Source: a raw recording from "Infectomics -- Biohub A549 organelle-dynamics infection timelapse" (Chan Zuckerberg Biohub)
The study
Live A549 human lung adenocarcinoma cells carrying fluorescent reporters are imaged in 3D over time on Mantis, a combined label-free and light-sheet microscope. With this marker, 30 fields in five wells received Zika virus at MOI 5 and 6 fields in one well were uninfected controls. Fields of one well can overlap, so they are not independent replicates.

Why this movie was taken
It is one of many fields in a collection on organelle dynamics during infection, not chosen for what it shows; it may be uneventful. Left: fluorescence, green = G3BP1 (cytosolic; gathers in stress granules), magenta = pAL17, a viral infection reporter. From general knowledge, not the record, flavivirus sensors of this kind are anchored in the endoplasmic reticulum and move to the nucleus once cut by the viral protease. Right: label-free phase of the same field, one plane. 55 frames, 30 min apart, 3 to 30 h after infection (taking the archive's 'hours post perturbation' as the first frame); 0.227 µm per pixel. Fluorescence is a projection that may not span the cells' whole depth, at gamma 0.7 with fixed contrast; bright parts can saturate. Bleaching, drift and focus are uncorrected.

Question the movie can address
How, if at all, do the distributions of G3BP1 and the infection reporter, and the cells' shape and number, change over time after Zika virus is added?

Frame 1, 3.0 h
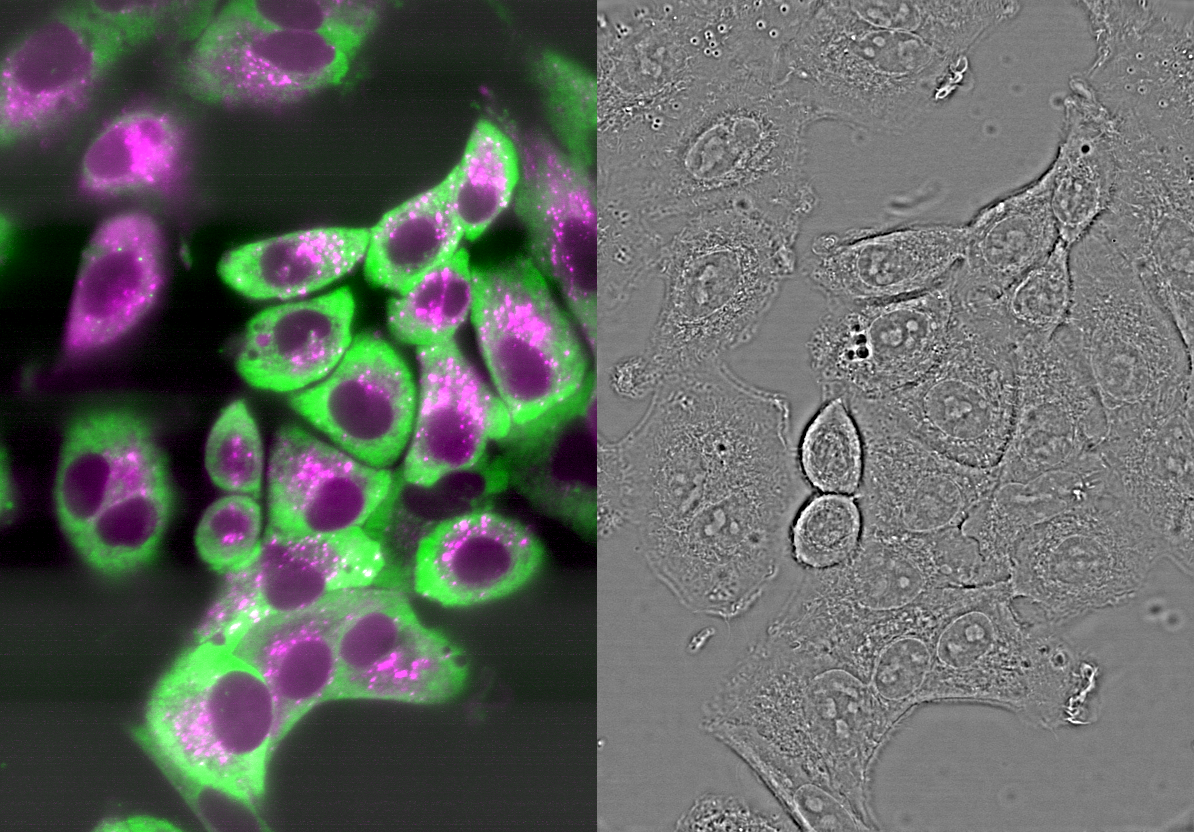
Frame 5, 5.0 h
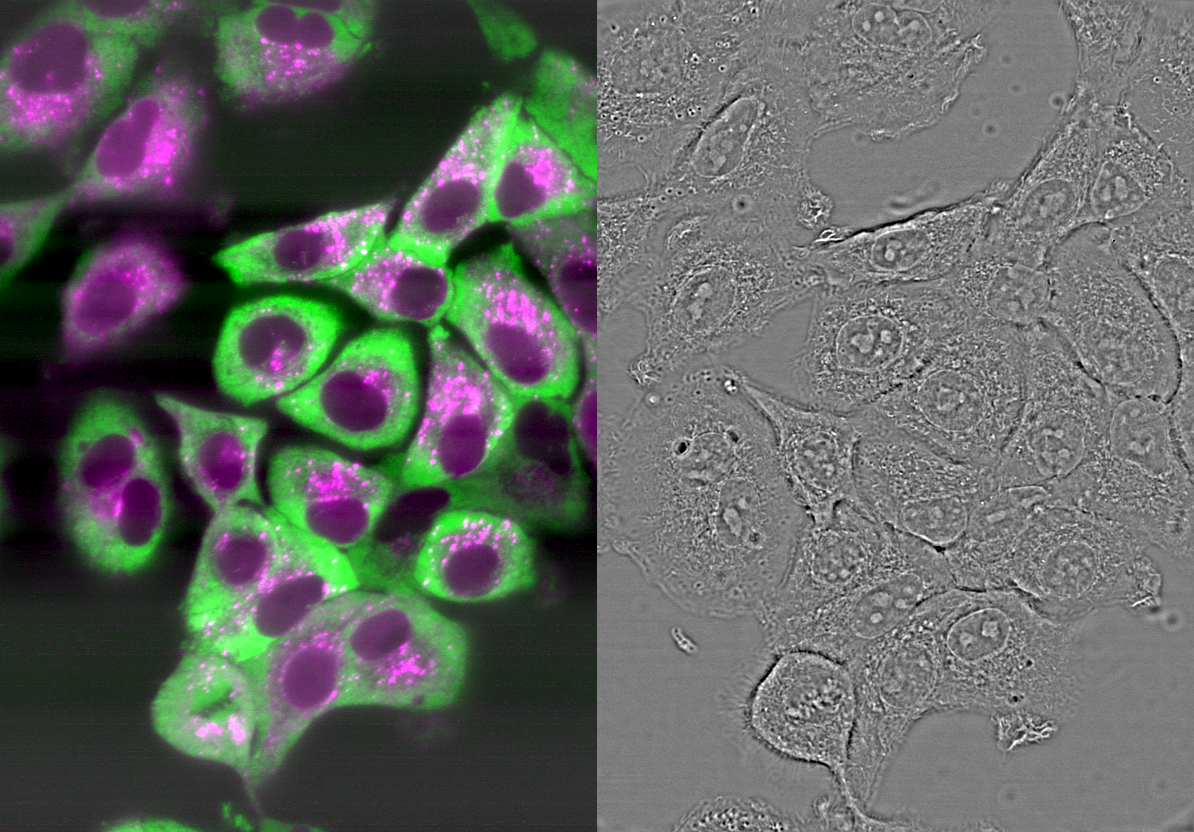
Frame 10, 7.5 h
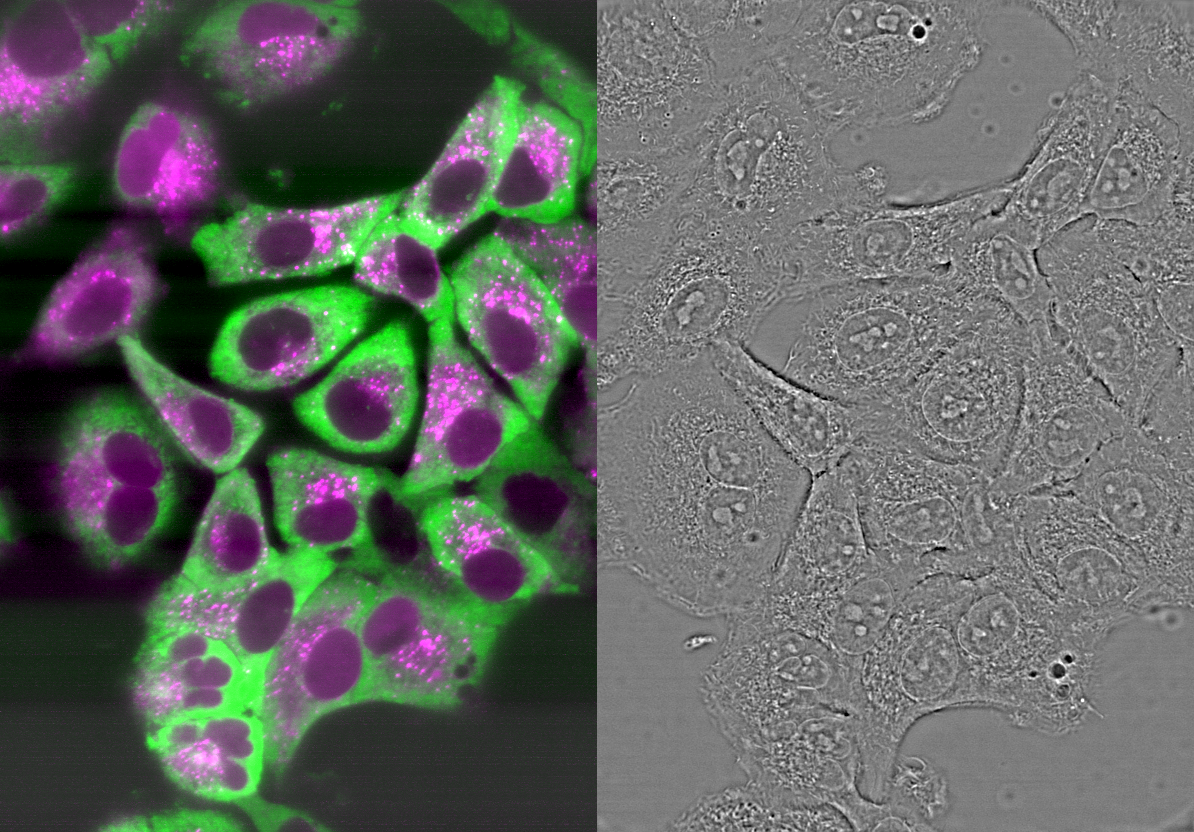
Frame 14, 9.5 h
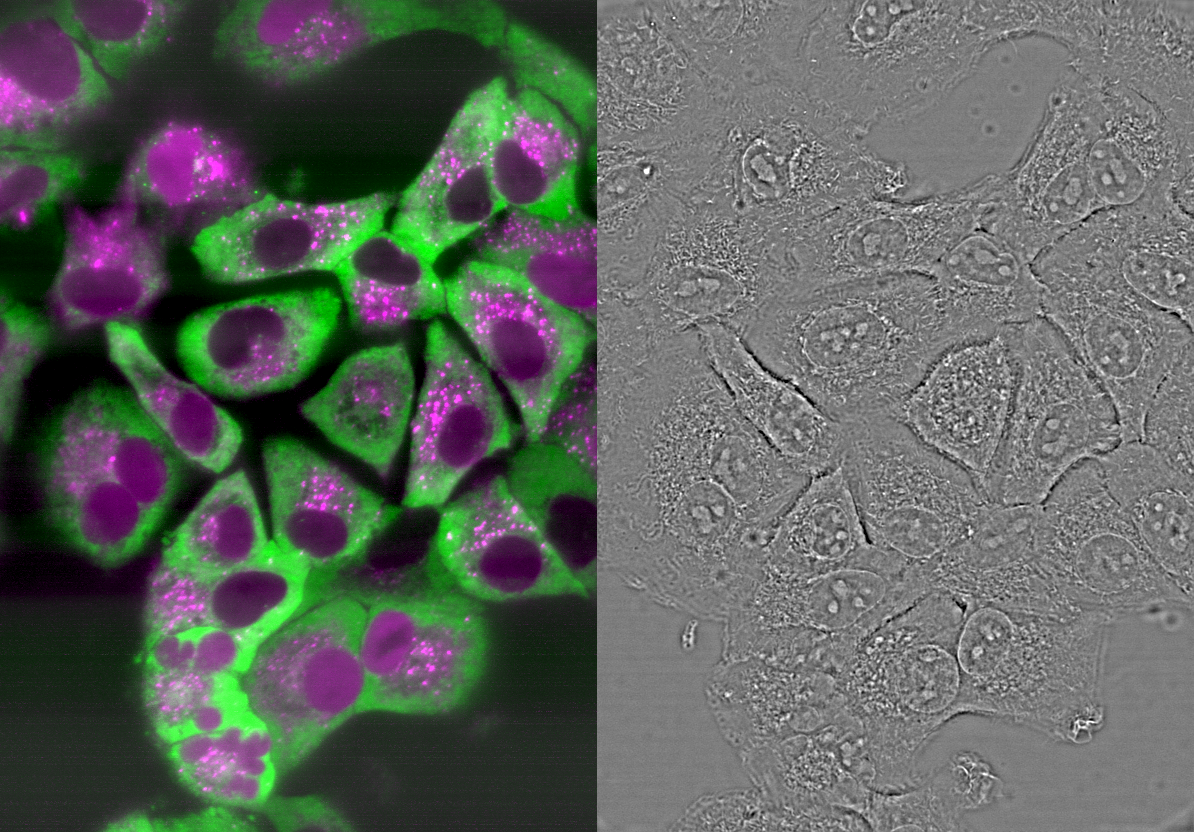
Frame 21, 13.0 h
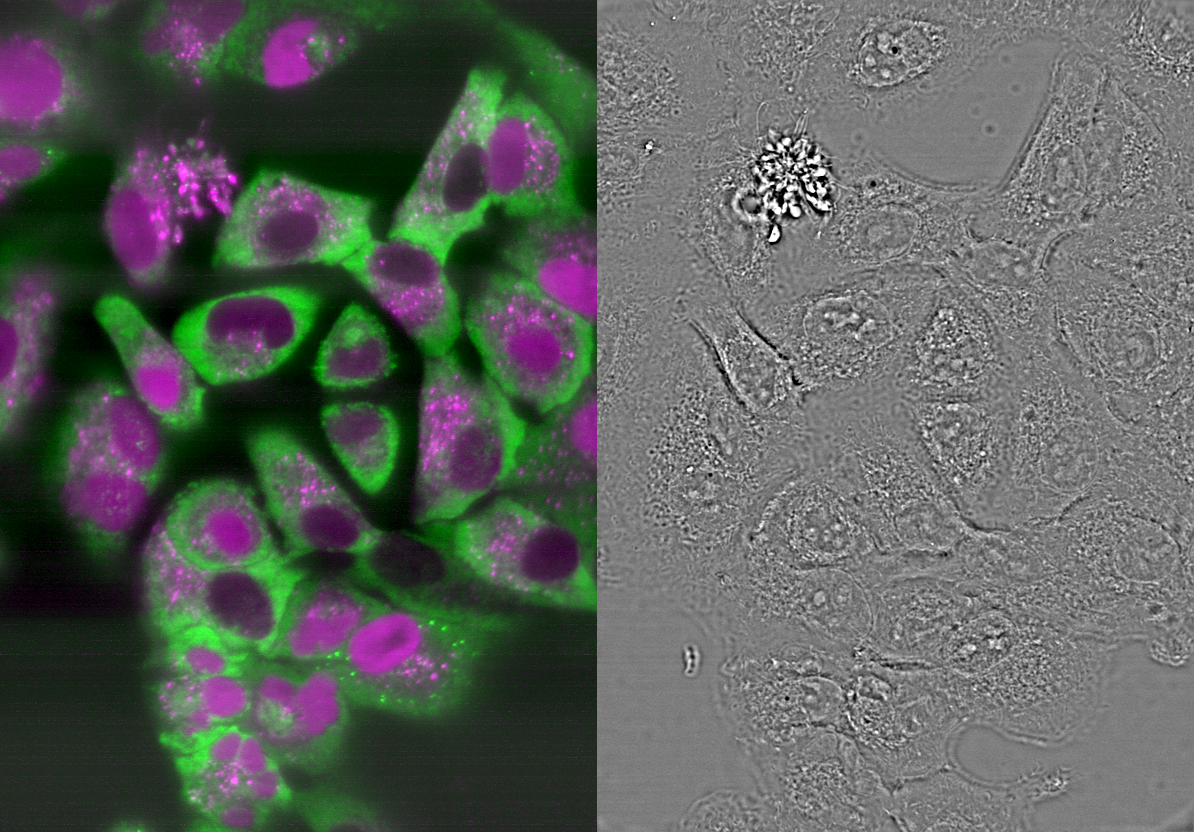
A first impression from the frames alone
Lineages that divide become sensor-positive, while cells that stay dark are not seen to divide for about a day. Seen: the presumed daughter pair at 3 h become the thin and rounded cells with the brightest pAL17 nuclei. The daughters of the 5.5, 10.0, 10.5 and 15.5 h divisions also gain nuclear pAL17. The triangular and lens-shaped cells had dim nuclei before mitosis and their daughters brighten afterwards. The tracked dark-nucleus cells spread without a visible division until one rounds at 30.0 h. Inference: cycling cells may be more permissive, open mitosis may expose or redistribute the sensor, or dark cells may be arrested by an interferon state. Sisters are not independent, some positive cells (binucleate, first dead) brightened without a division, and the 10.5 h cell began brightening before dividing. Frames between those displayed, and cells leaving the field, limit the count.

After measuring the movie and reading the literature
Dividing cells light up; pattern fails in other wells
In this field all six human lung cell lineages seen dividing after Zika virus was added later showed the infection signal while seven tracked unlit cells were not seen to divide, but six tracked cells that never divided also lit up, and in three other infected wells some unlit cells divided and left unlit daughters, so division is neither needed nor sufficient for the signal.

The question is whether cells that pass through mitosis after Zika virus is added are the ones that activate the viral reporter, while unlit cells do not divide. Two tests decide it: whether non-dividers light up, and whether divided cells can stay dark. Both came out against the claim. A third, the division rate of dark cells against matched controls, was not run.

In the main field the description is largely accurate. Every frame was examined and nuclear signal followed. Seven large cells kept dark nuclei (0.11-0.16), none seen to divide before one rounded in the last frame. Six of six dividing lineages ended positive, four by measurement, the triangular cell's daughters only weakly.

But six tracked cells that never divided became as bright (0.37-0.58). The contrast, 6/6 dividers against about 8/16 non-dividers, is borderline and post hoc (p=0.051). Onset is not locked to mitosis either. Non-dividers rose at 9-13 h; one lineage was already elevated before dividing; the earliest pair waited more than 7 h, the triangular daughters 5-7 h, the lens-shaped cell's daughters under 2 h.

Other wells break the rule. In C5 the daughters of the frame-9 division stayed at 0.13-0.20 to the end; those of the frame-24 division, nearer threshold, drifted down from 0.25 to 0.16-0.20. In C6 the frame-11 and frame-34 divisions left dark daughters for about 20 and 10 h. Dark cells also divided late in C5 (frame 47) and B6 (frame 52), with follow-up too short to judge the daughters. Some dividers elsewhere did turn positive (C5 frame 1, B6 frame 9). Daughters in two uninfected fields stayed near baseline, the highest 0.25 in a sensor-bright cell that read 0.22 before, so nuclear-envelope breakdown alone does not load the nucleus.

Seen: division is neither necessary nor sufficient for the signal in these movies. Inferred: ordinary proliferation and incomplete infection overlapped by chance in a small field. Untested: a weak dependence on cell-cycle phase, and an interferon-like arrest that might explain the seven undividing cells. Counterexamples were sought by eye and sisters are not independent, so no rate is claimed. A low-sensor C5 cell with G3BP1 puncta and dark nuclei shows that dark is not proof of uninfected.

No paper accompanies the record. The nearest work opened, an ER-anchored dengue reporter that turns nuclear from about 8 h (PMC9640912), agrees with the timing. Nothing new remains that repeats.

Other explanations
1) Cycling cells are more permissive, as a weak bias (about 15%). For: 6/6 dividing lineages positive in D5. Against: non-dividers equally bright; 4 divided lineages in C5 and C6 stay dark. Untested: cell-cycle phase at infection.
2) Open mitosis lets sensor into the nucleus (under 3%). For: lens daughters brighten within 2 h. Against: control daughters stay near baseline (valid spots 0.11-0.19, with one sensor-bright cell 0.25 soon after division, later 0.16-0.19, from 0.22 before); 3 infected lineages long dark after division; delays of 5 to over 7 h in two D5 lineages.
3) Dark cells held in an interferon or stress state (about 10%). For: interferon strongly restricts Zika in A549 (PMC7290589); 0 of 7 tracked dark D5 cells divide for about a day, unexplained here; one gains G3BP1 puncta at 30 h. Against: dark cells divide in C5, C6 and B6. Untested: no interferon readout and no matched control division rate.
4) Sensor-expression differences (contributory). A low-sensor C5 cell that divides at f10-11 develops G3BP1 puncta and vacuoles with dark nuclei, so dark need not mean uninfected; this also weakens my dark-daughter counterexamples, though those named above visibly carry cytoplasmic sensor.

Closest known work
Nearest: PMC9640912 (opened, passages), FlavER, an ER-anchored reporter freed by the viral protease, nuclear from about 8 h after dengue infection and rising. Same: reporter type (pAL17's design is assumed) and onset time. Differs: dengue, transfected reporter; the passages returned for division, mitosis and cell cycle describe no lineages. PMC8691090 (opened, passages): Zika in A549; its abstract says cell-cycle arrest was found to promote viral replication, opposite to the reader's idea; no live lineages. PMC5180086 (opened, passages): Zika lowers proliferation and causes abnormal mitoses in neural progenitors; effect of virus on mitosis, not the reverse. PMC7290589 (opened, passages): interferon restricts Zika over 100-fold in A549; no divisions. PMC3715512 and PMC3497033 (not opened): cell-cycle dependence of influenza and Ebola infection. Left as new: nothing that repeats; no lineage-resolved flavivirus study turned up in these limited searches.

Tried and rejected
Automatic segmentation merged sensor-rich cytoplasm before about 9 h; waypoints with a low-green subset were used instead. Spots that missed the nucleus on the thumbnails were discarded (D6_0007 f28 0.01 and 0.16, D6_0002 f28 0.03, C5 f46 0.26, C6 f40 0.00). Positive check: bright non-dividers read 0.84-0.87. The B6 f15 lineage was dropped as a counterexample: its daughter varies 0.18-0.39 and the other reads 0.22 at f50. Not run: division rates of dark, positive and control cells on matched cell-hours; mitoses in controls were only judged by eye (at least a dozen per field) in denser fields. Projection and display: out-of-focus cytoplasm above or below the nucleus can raise nuclear readings and a shallow projection could lower them, and saturation caps bright nuclei; none of these would create a division or the several-fold positive/dark gap after 15 h. Selecting one field and a few lineages could produce the reported segregation, and is my main explanation.

